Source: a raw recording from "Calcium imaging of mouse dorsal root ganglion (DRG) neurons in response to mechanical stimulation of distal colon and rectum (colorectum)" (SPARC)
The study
The authors remove mouse colorectum with its spinal nerves and T12 to S1 DRGs attached, keep them in 32-34°C Krebs solution, stimulate the colorectum mechanically and then chemically, and image one whole DRG at a time. The aim is to characterise the chemosensitivity of colorectal afferents and map where they lie.

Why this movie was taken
It is one of many recordings made across ganglia, mice and stimuli, and was not chosen for what it shows. It films the L1 DRG of a female, 20.1 weeks, zymosan group. VGLUT2 sensory neurons express GCaMP6f, brighter when calcium rises. Judging by the file name, the stimulus is probably graded colorectal distension (15 to 60 mmHg); onset times are not recorded. Only a small share of a ganglion's neurons serve the colon. Top: widefield fluorescence, reduced in size. Bottom: same field, aligned, each spot's rise over baseline relative to its surroundings (black none, white 4%), lightly smoothed; it hides field-wide changes, and movement, focus shifts or debris can light it up. 175 frames, 0 to 34.8 s, one kept in 12, so brief events can be missed. Scale not recorded.

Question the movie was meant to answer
Do any neurons in this ganglion change calcium during the recording, and if so where and when?

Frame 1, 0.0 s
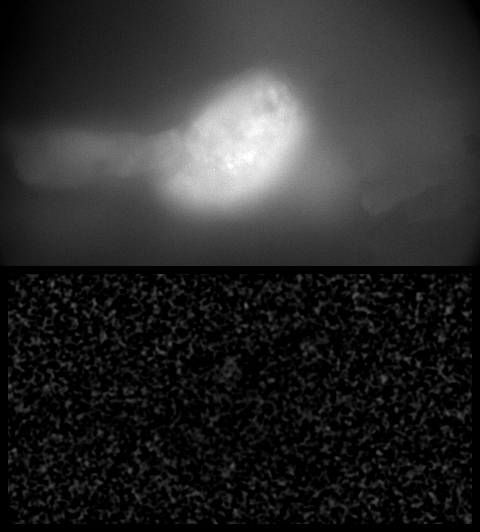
The L1 dorsal root ganglion holds the cell bodies of sensory neurons. Each has a single axon that splits, one branch running to peripheral tissue and the other through the dorsal root toward the spinal cord. In mice, colonic afferents reach thoracolumbar ganglia such as this one mainly through the splanchnic nerves, alongside far more numerous neurons serving skin, muscle and other targets.

Distension should stretch colonic endings, open mechanosensitive channels and set off spikes. Those that invade the soma open voltage-gated calcium channels, and GCaMP6f brightens as calcium enters. Stepped pressure can therefore pick out the few colonic somata by their responses. Zymosan, given to inflame the colon, often sensitises such afferents in other work, but one ganglion cannot test that.

At the start the ganglion appears largely at rest. Its packed VGLUT2 neurons glow with baseline GCaMP6f, a few somata standing out, while the attached trunk of axons, root or spinal nerve, is dimmer. That brightness reflects indicator content and tissue depth as well as calcium, so bright cells need not be firing. The rise map shows no clear soma-shaped signal, only a faint, diffuse patch near the ganglion's margin on the trunk side, possibly slightly raised calcium or slight tissue movement.

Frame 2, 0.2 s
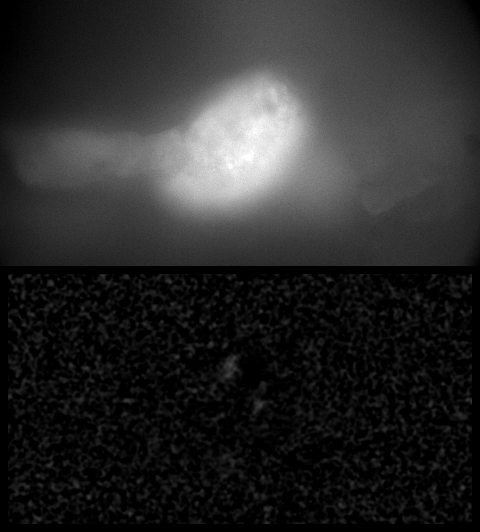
A neuron deep among the bright somata has probably fired. A compact, roughly soma-sized patch appears there within 0.2 s, about 1.2% above its surroundings, while the diffuse patch near the trunk-side margin persists and is a little stronger, at about 1%.

The two patches need not share a cause. GCaMP6f can report a spike burst within 0.2 s, and the ganglion holds its position as the deeper patch appears, so a shift of the whole tissue does not explain it. A deep soma, blurred by scattering and diluted by out-of-focus glow, could look this weak, although in lumbosacral ganglia recorded the same way a single spike usually gives more than 3% (PMC6513768). In a separate recording of this ganglion during mucosal flow, the same spot flashes repeatedly to about 2%, which favours a real cell.

The marginal patch is elongated, broader than a single soma and darkened on its inner side, so a local tilt or focus change suits it better. A firing soma should now decay in place over about a second.

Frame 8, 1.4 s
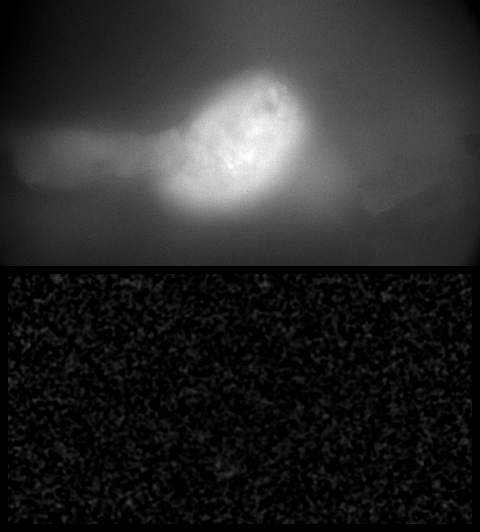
The neuron deep among the bright somata appears to clear its calcium. Its compact patch is about 1.2% above its surroundings at 0.2 and 0.4 s, falls to 0.7% at 0.6 s and about 0.4% at 0.8 s, and is lost by about 1.0 s. A fast rise followed by a smooth decay in place is what a short burst would give, though the decay is quick and the signal weak, so this remains a probable response rather than a certain one.

The marginal patch behaves differently. It is still raised at 1.0 s and fades only by about 1.4 s, together with the dark zone inside it. The ganglion's position stays steady while both patches fade, so settling of the whole tissue is not supported, but a local tilt or focus change at the margin would not show as a sideways shift.

A very faint, diffuse rise lingers at the ganglion's edge on the side away from the first patch. It is barely above the flicker and sits where the tissue curves out of focus, so it is probably not a responding cell.

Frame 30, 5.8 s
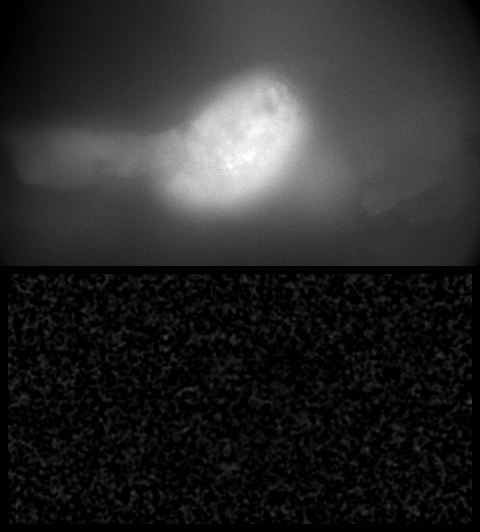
No neuron gives a convincing calcium response between 1.4 and 5.8 s, and the soma that flashed at the start stays quiet. A weak rise of up to about 1% builds from about 1.8 to 2.2 s at the trunk-side margin, at or near the first patch, is strongest at 3.6 s, then weakens unevenly into the flicker.

A colonic neuron firing slowly could produce such a rise and fall. However, the tissue on the ganglion side darkens whenever the margin brightens, and at 1.4 to 1.6 s, as the margin dims, that inner tissue brightens faintly instead. Subtracting the surroundings would darken a ring around an active soma, so a one-sided exchange between two neighbouring sites fits a small local tilt or focus change better.

Ganglion and trunk do not measurably shift sideways during this time, so nothing yet suggests a pull through the attached nerves. The faint rise at the opposite edge lingers weakly without becoming soma-shaped, probably a slow focus effect.

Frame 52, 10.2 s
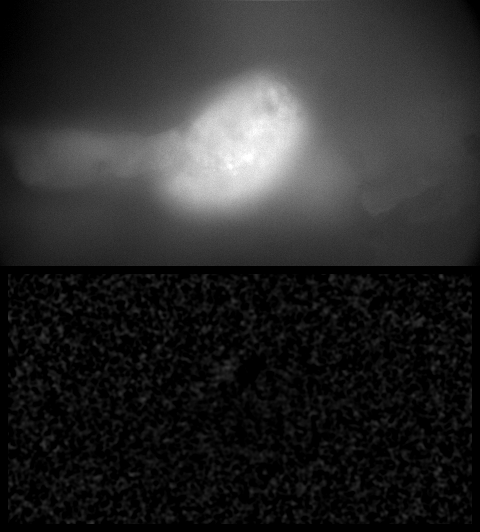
No neuron has given a convincing calcium response by 10.2 s, but the ganglion has been pulled a little sideways and is being held there. From about 9.2 to 9.8 s the ganglion, its trunk and the surrounding tissue shift together across the trunk's axis by about 0.2% of the ganglion's length. A smaller shift the other way at 7.2 to 7.8 s had reversed by 8.0 s. A held shift suits the start of a low-pressure distension pulling on the attached nerves, though a disturbance of the bath is also possible.

The weak marginal rise returns by 6.6 s and lasts to about 9.0 s, with the tissue inside it dark. As the shift begins, at 9.2 to 9.4 s, that inner tissue brightens by nearly 1% and the margin dims; by 10.2 s the two have swapped back. Resting neurons have little calcium to lose, so GCaMP6f should not swing from above baseline to below it within a second. A local tilt or focus change, disturbed by the pull, explains this better than firing.

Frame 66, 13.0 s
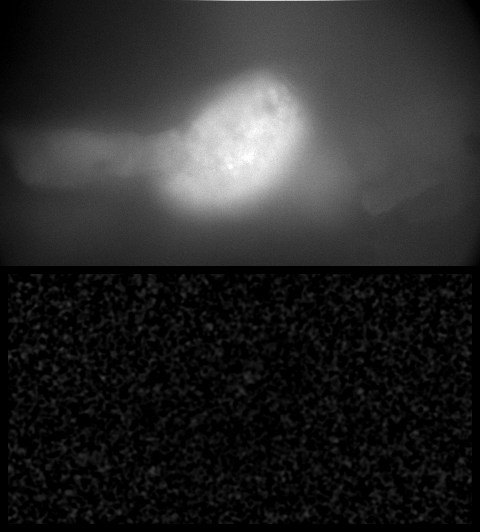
No neuron has given a convincing calcium response by 13.0 s, although the ganglion is still held in its shifted position. The weak marginal rise and the dark zone inside it fade together by about 10.6 s, while ganglion and trunk stay displaced by about 0.2% of the ganglion's length. Their fading is therefore not a return of the whole tissue; a local relaxation of tilt or focus is likelier than two calcium signals of opposite sign clearing together.

From about 11.2 s a faint rise, about half a percent, builds in the inner tissue that was dark at 10.2 s and bright at 9.2 to 9.4 s, is strongest near 12.2 s and is weakening by 13.0 s. A weakly firing or deep neuron could look like this, and its return to one site keeps that possible. However, the same tissue has already dipped below baseline, and it neither sharpens nor brightens further.

If this held shift marks the lowest distension pressure, which is my guess, it has not driven a clear response in the neurons in focus.

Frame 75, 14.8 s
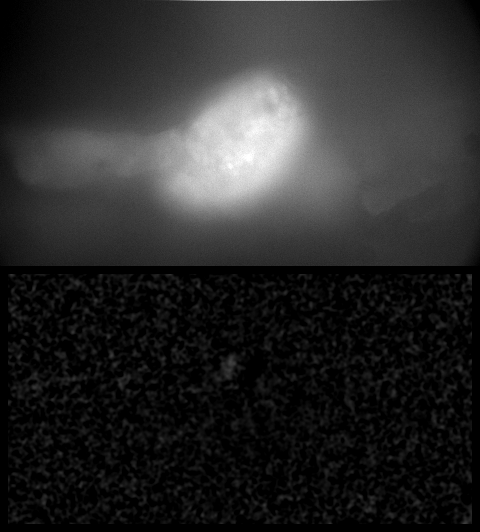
No neuron has given a convincing calcium response by 14.8 s, and the pull on the ganglion has just been released. Ganglion, trunk and surroundings return to their starting position at 14.2 s, after a hold of just under 5 s. Earlier work with this preparation stepped colorectal pressure in 5 s holds (PMC6513768), so the shift probably marked a distension step and its release, although pressure itself is not recorded.

The faint inner rise is lost by about 13.6 to 14.0 s, and a marginal rise returns, reaching about 1% at 14.8 s with the tissue inside it dark. At 14.4 s the two sites exchange for a moment: the inner tissue jumps from about 1% below its usual level to 0.7% above and is back down by 14.6 s, with the margin doing the opposite. GCaMP6f in a soma usually takes 1 to 2 s to recover (PMC6513768), so calcium cannot explain so fast a reversal. A local tilt or focus change disturbed by the release can, and that weakens the idea that the inner rise was a weakly firing neuron.

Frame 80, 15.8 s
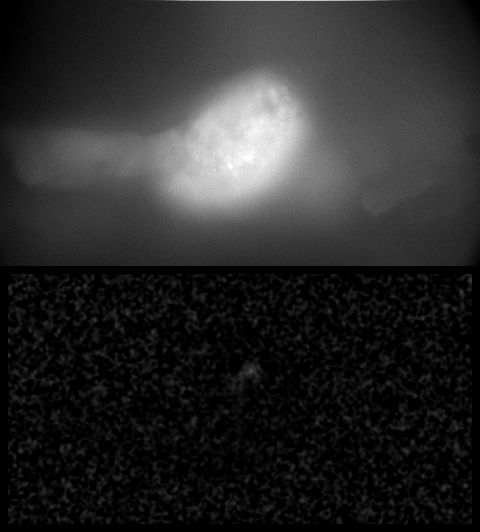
The ganglion is being pulled again, and the inner site near the trunk-side margin brightens as this begins. The marginal rise weakens through 15.4 s, the inner rise appears by 15.6 s and reaches about 1% at 15.8 s, on or close to the tissue that was dark at 14.8 s, while the former marginal patch falls dark. At 15.8 s ganglion, trunk and surroundings start to shift the same way as they did from 9.2 s.

The deeper rise has a more compact centre than before, despite a diffuse tail toward the margin, and tissue on both sides of it is dark, as background subtraction could produce around an active soma. A colonic neuron firing as its endings are stretched would also brighten at about this moment. However, the same two sites exchanged brightness when the earlier shift began, and that exchange could be far too fast for calcium, as at 14.4 s. A local tilt at the start of a new pull is therefore the likelier explanation. If a neuron is firing, its soma should brighten well beyond this level, or decay in place to its own baseline.

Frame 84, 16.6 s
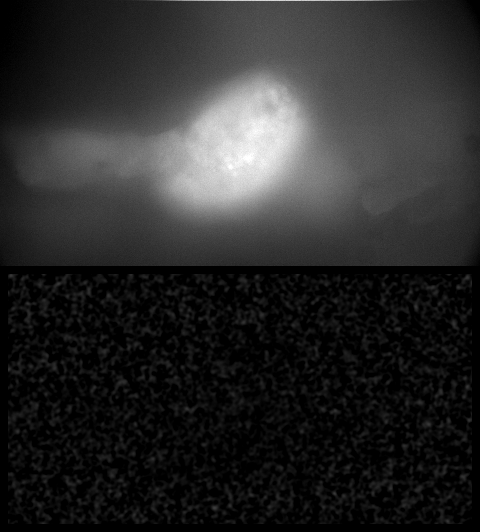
No neuron has sustained a calcium response by 16.6 s, although the ganglion has now been pulled further than before. Ganglion, trunk and surroundings complete their shift by about 16.2 s and stay there, about 0.5% of the ganglion's length from rest, roughly twice the first displacement. A larger second hold would suit a higher distension pressure.

The rise just inside the trunk-side margin loses its diffuse tail first, leaving a small compact spot at 16.0 s that weakens at 16.2 to 16.4 s and is gone by 16.6 s. It fades in place, without a clear dip at its site, so a neuron that fired a spike or two as stretch began remains possible. However, it lasts about a second around the moment the tissue starts to move, never goes beyond about 1%, and is confined to the site that exchanges brightness with the margin. A tilt during the movement therefore remains likelier. A stronger, compact rise here while the tissue is still would favour a real cell.

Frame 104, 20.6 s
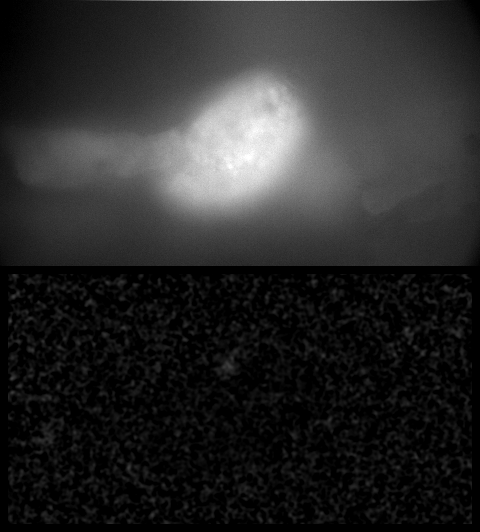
A small neuron at the trunk-side end of the ganglion may have flashed briefly, but no neuron has responded clearly to the second pull by 20.6 s. The ganglion stays displaced until 20.4 s and snaps back at 20.6 s, a hold of just under 5 s, like the first.

At 20.2 to 20.4 s, while the tissue is still, a compact spot near the trunk junction rises by about 1.7%, then 1%, and is gone at 20.6 s. It is close to the noise, but the same spot flashes to about 2% in a repeat distension recording of this ganglion, so a weakly active soma is plausible.

The site just inside the margin brightens by about 0.7% around 17.6 to 18.0 s and again weakly from about 19 to 20.2 s, exchanging with the margin at 16.8 s and at 20.6 s. That last swap coincides with the snap back, so it is better explained by tissue mechanics than by calcium. The far trunk also brightens faintly at 20.6 s; axonal calcium cannot be excluded, but it too coincides with the movement.

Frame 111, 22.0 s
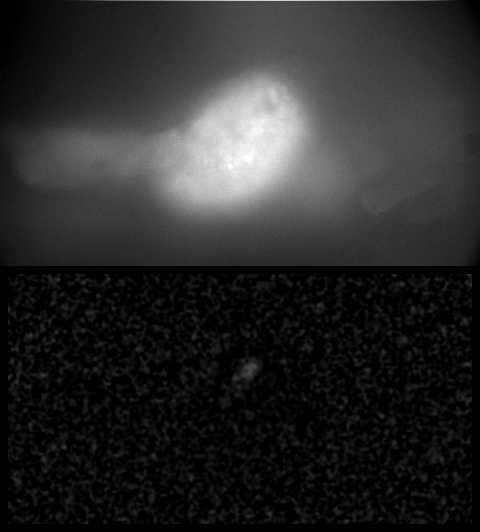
A neuron just inside the trunk-side margin may again be taking up calcium, but the signal repeats what happened around the earlier pulls. The marginal rise weakens at 20.8 s and has faded by about 21.0 to 21.2 s, together with the faint brightening of the far trunk, while ganglion and trunk remain near their resting position after the release. A lingering tilt or focus change settling fits that joint loss better than axons and a soma clearing calcium in step.

A rise then appears at 21.8 s at or near the inner site and strengthens to slightly over 1% by 22.0 s. It has a fairly compact centre, a weak tail and dark flanks on both sides, and it starts from near baseline rather than from a dip. Those features suit a soma starting to fire, and the tissue has not yet shifted sideways. However, this site also brightened just before or as the displacement began at 9.2 and 15.8 s, so it may report a local tilt as tension builds. Continued growth in place would favour a neuron; another reversal, movement.

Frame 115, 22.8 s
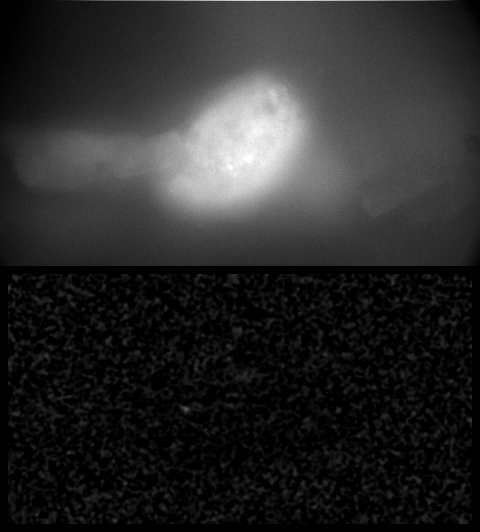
The ganglion has been pulled further again, and no neuron has sustained a calcium response by 22.8 s. Between 22.0 and 22.2 s ganglion, trunk and surroundings jump the same way as before and stay there, about 0.8% of the ganglion's length from rest. Three displacements of growing size fit rising distension pressure.

The rise just inside the trunk-side margin is strongest at 22.2 s, at about 1%, becomes more compact by 22.4 s, weakens at 22.6 s and is almost lost by 22.8 s. A colonic neuron that fired a few spikes at stretch onset and then cleared its calcium could do this. However, the rise began slightly before the visible shift, its site has exchanged brightness with the margin at earlier shifts, and it never reaches the size expected of a clear spike.

The thin streak and tiny spot that appear near the junction of trunk and ganglion are probably part of a dust ring fixed on the optics, exposed because the tissue has moved beneath it. They are not cells and carry no calcium signal.

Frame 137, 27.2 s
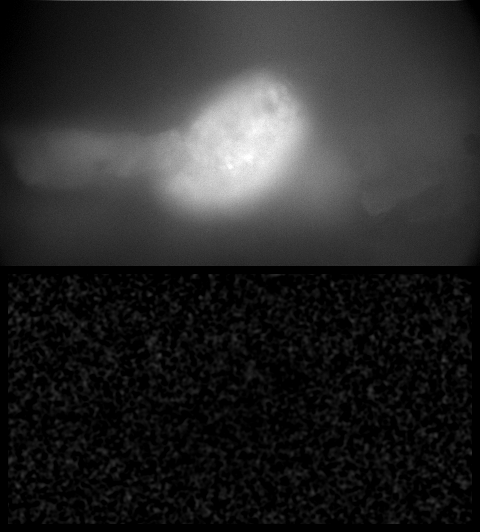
The inner site near the trunk-side margin gives its strongest rise so far while the ganglion is held displaced, but it still does not separate cleanly from movement. It first dips at 23.0 s, climbs from 23.4 s, holds at about 1.5% from 23.8 to 25.2 s and has mostly faded by 25.8 s. A weak remnant lasts to about 27.0 s. Ganglion and trunk stay displaced until 26.8 s and snap back at 27.0 s, again after just under 5 s.

The rise begins and ends while the tissue's sideways position is steady, which keeps a colonic neuron firing under maintained stretch possible. However, the patch's trunk side darkens while it is bright, the site fell below its usual level at 23.0 s only half a second after being bright, and a single spike usually gives more than 3% in such recordings (PMC6513768). A local tilt or focus change therefore remains somewhat likelier. The thin streaks at the trunk junction persist through 26.8 s and vanish with the snap back, as dust marks on the optics would once the tissue realigns.

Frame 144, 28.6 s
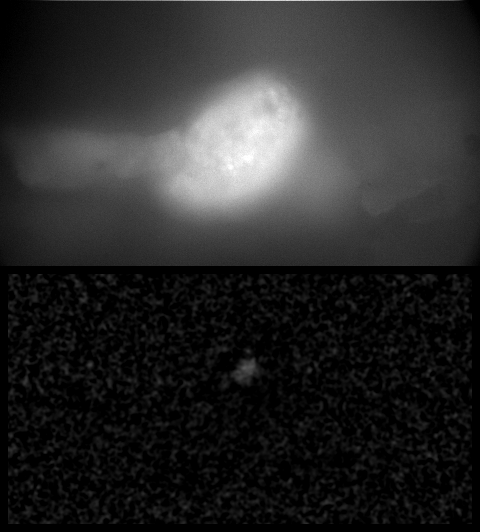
The inner site near the trunk-side margin brightens again as the ganglion starts to move a fourth time. After a quiet spell near the resting position, a faint rise appears at 28.2 s, becomes clear at 28.4 s and is stronger at 28.6 s, at roughly 1.3%. At 28.6 s ganglion, trunk and surroundings begin to shift the same way as before.

A neuron or small cluster responding to distension would brighten at about this moment, and the rise grows in place from near baseline, as GCaMP6f would during a burst. However, the first clear brightening slightly precedes the visible shift, as it did at 21.8 to 22.2 s, which could mean early tension tilting the tissue.

The patch is also irregular, with dark tissue on its trunk side, and spans about an eighth of the ganglion's length. That is probably wider than one DRG soma, though scattered light from a deep cell would spread it. Continued brightening followed by a smooth decay would favour firing; another swap with its flank would not.

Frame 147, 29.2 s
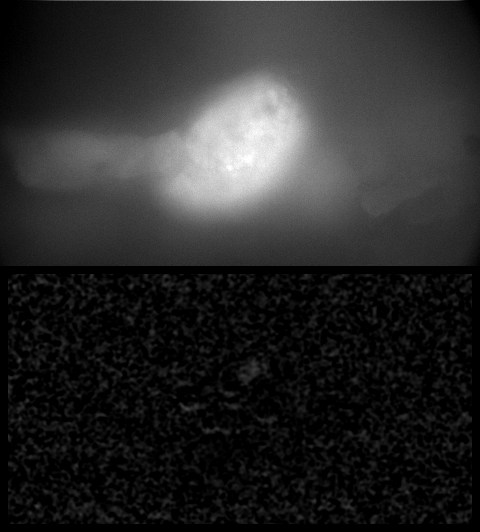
No neuron has responded clearly as the ganglion reaches its largest displacement. By 28.8 s ganglion and trunk have moved about 1.2% of the ganglion's length from rest, the fourth and biggest shift, as the highest distension pressure might produce. The rise near the trunk-side margin holds at about 1.2% at 28.8 s, weakens at 29.0 s and is down to about 0.8% by 29.2 s.

It fades largely in place, without a swap to its flank so far, so calcium clearance after a brief burst at stretch onset remains possible. However, it peaks while the tissue is moving, and the same site has brightened around each earlier pull without growing to the size of a clear spike.

The thin, roughly parallel streaks that appear from 28.8 s near the trunk junction and among the bright somata are probably edges of dust rings on the optics. They stay fixed as the tissue shifts under them, so they confirm the size of the movement but are neither cell outlines nor active neurons.

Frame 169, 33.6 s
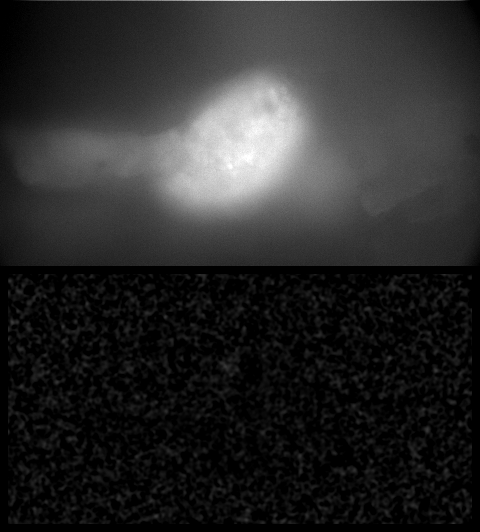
No neuron shows a convincing response through the largest displacement, which holds until about 33.2 s and snaps back by 33.6 s. With this release, four shifts have each lasted just under 5 s and grown evenly, at about 0.2, 0.5, 0.8 and 1.2% of the ganglion's length. That strongly suggests the four 5 s pressure steps of 15, 30, 45 and 60 mmHg used in this preparation (PMC6513768), although pressure itself is not recorded here.

The inner patch regains about 1.1% near 29.6 to 30.0 s, with its trunk-side flank dark, declines unevenly to about 32.2 s and rises again to 33.0 s. Firing that adapts under maintained stretch could decline this way. By 33.6 s, however, its site is dark and the marginal tissue is raised: the swap again accompanies the release, and calcium would not clear to below baseline so quickly.

The thin arcs and the small ring at 30.6 s vanish with the snap back, as dust on the optics would. A weak response hidden beneath the movement cannot be excluded.

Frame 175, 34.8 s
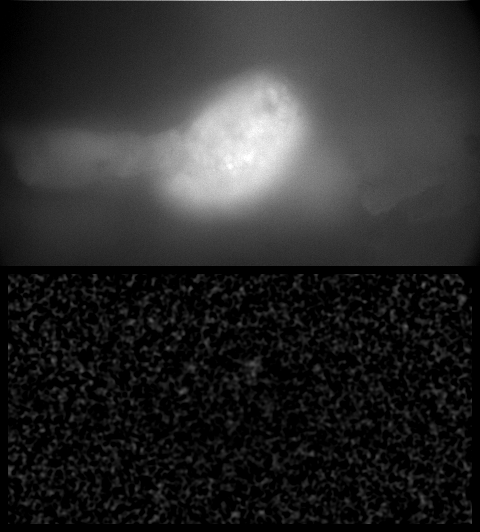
No neuron gives a convincing calcium response in the last second, and the ganglion stays near its resting position. The marginal rise and the dark zone inside it strengthen slightly at 33.8 s and fade by 34.2 s. From 34.2 s a faint rise returns at the inner site and reaches about 1% at 34.8 s. Some of that last step is probably noise, because flicker grows across the whole field, even outside the tissue.

A neuron starting to fire could look like this, but the site was below baseline less than half a second earlier, so it again behaves like tissue tilting locally after the release.

Over the 34.8 s, then, the ganglion was probably stretched four times through its nerves, yet no soma gave a clear response tied to those pulls. The margin and inner site look mechanical. The likeliest neuronal signal is the small deep flash at 0.2 to 0.6 s, before the first pull, with a weaker candidate near the trunk junction at 20.2 s. Very weak or deep responses could still be missed.

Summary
The L1 ganglion houses sensory neurons, a minority of which probably serve the colon. Stretch should open mechanosensitive channels in their endings and trigger spikes; spikes reaching the soma admit calcium through voltage-gated channels, brightening GCaMP6f. Here the neurons kept a stable, uneven resting glow, and none gave a strong response.

The tissue itself did respond. Ganglion, trunk and surroundings shifted together four times, at about 9.4 to 14.2, 15.8 to 20.6, 22.2 to 27.0 and 28.6 to 33.6 s, by roughly 0.2, 0.5, 0.8 and 1.2% of the ganglion's length, returning near rest in between. This matches the four 5 s steps of 15, 30, 45 and 60 mmHg used in this preparation (PMC6513768). A repeat distension recording shows the same pattern, and two mucosal-flow recordings do not.

Two neighbouring sites, the trunk-side margin and tissue just inside it, exchanged brightness throughout, most strongly (about 1.5%) at 23.8 to 25.2 s. They can swap within 0.2 s, too fast for calcium. Thin streaks and rings were dust on the optics.

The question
The movie answers only partly: no neuron shows a clear calcium change tied to the presumed distension steps. The best neuronal candidate lies among the bright somata in mid-ganglion: a compact, roughly soma-sized flash of about 1.2% at 0.2 to 0.4 s, fading by 1.0 s while the tissue is still and before the first pull. The same spot flashes in the repeat distension recording and repeatedly, to about 2.4%, during one of two mucosal-flow recordings. A second, weaker candidate sits near the trunk junction at 20.2 to 20.4 s (about 1.7%) and also flashes in the repeat. Elsewhere, soma-sized transients of 3% should have been detected and most of 2%, but not of 1%, so weaker or deeper responses could be missed.

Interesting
1. The ganglion moves in graded steps, probably because the distending colon pulls on its nerves or disturbs the chamber. The movement is certain, and its link to pressure very likely. It could also activate or mask neurons near the trunk. A pressure trace, slack in the nerve and distension after cutting it would separate these.

2. The mid-ganglion candidate is silent during all four pulls, yet an equivalent spot is active during mucosal flow in one recording. It may be a mucosal afferent, a class that in lumbosacral ganglia responds to flow but not distension (PMC6513768), or a spontaneously active cell unrelated to the colon. Confidence is moderate that it is a neuron, low about its class. Repeated flow and distension with retrograde labelling from the colon would test this.

3. The few flashes seen do not follow the pulls, so they may be spontaneous. Zymosan could raise afferent excitability, or this may be normal background firing. Confidence is low from 35 s and one ganglion. Longer unstimulated recordings from saline and zymosan mice, with a final high-potassium challenge, would show which.

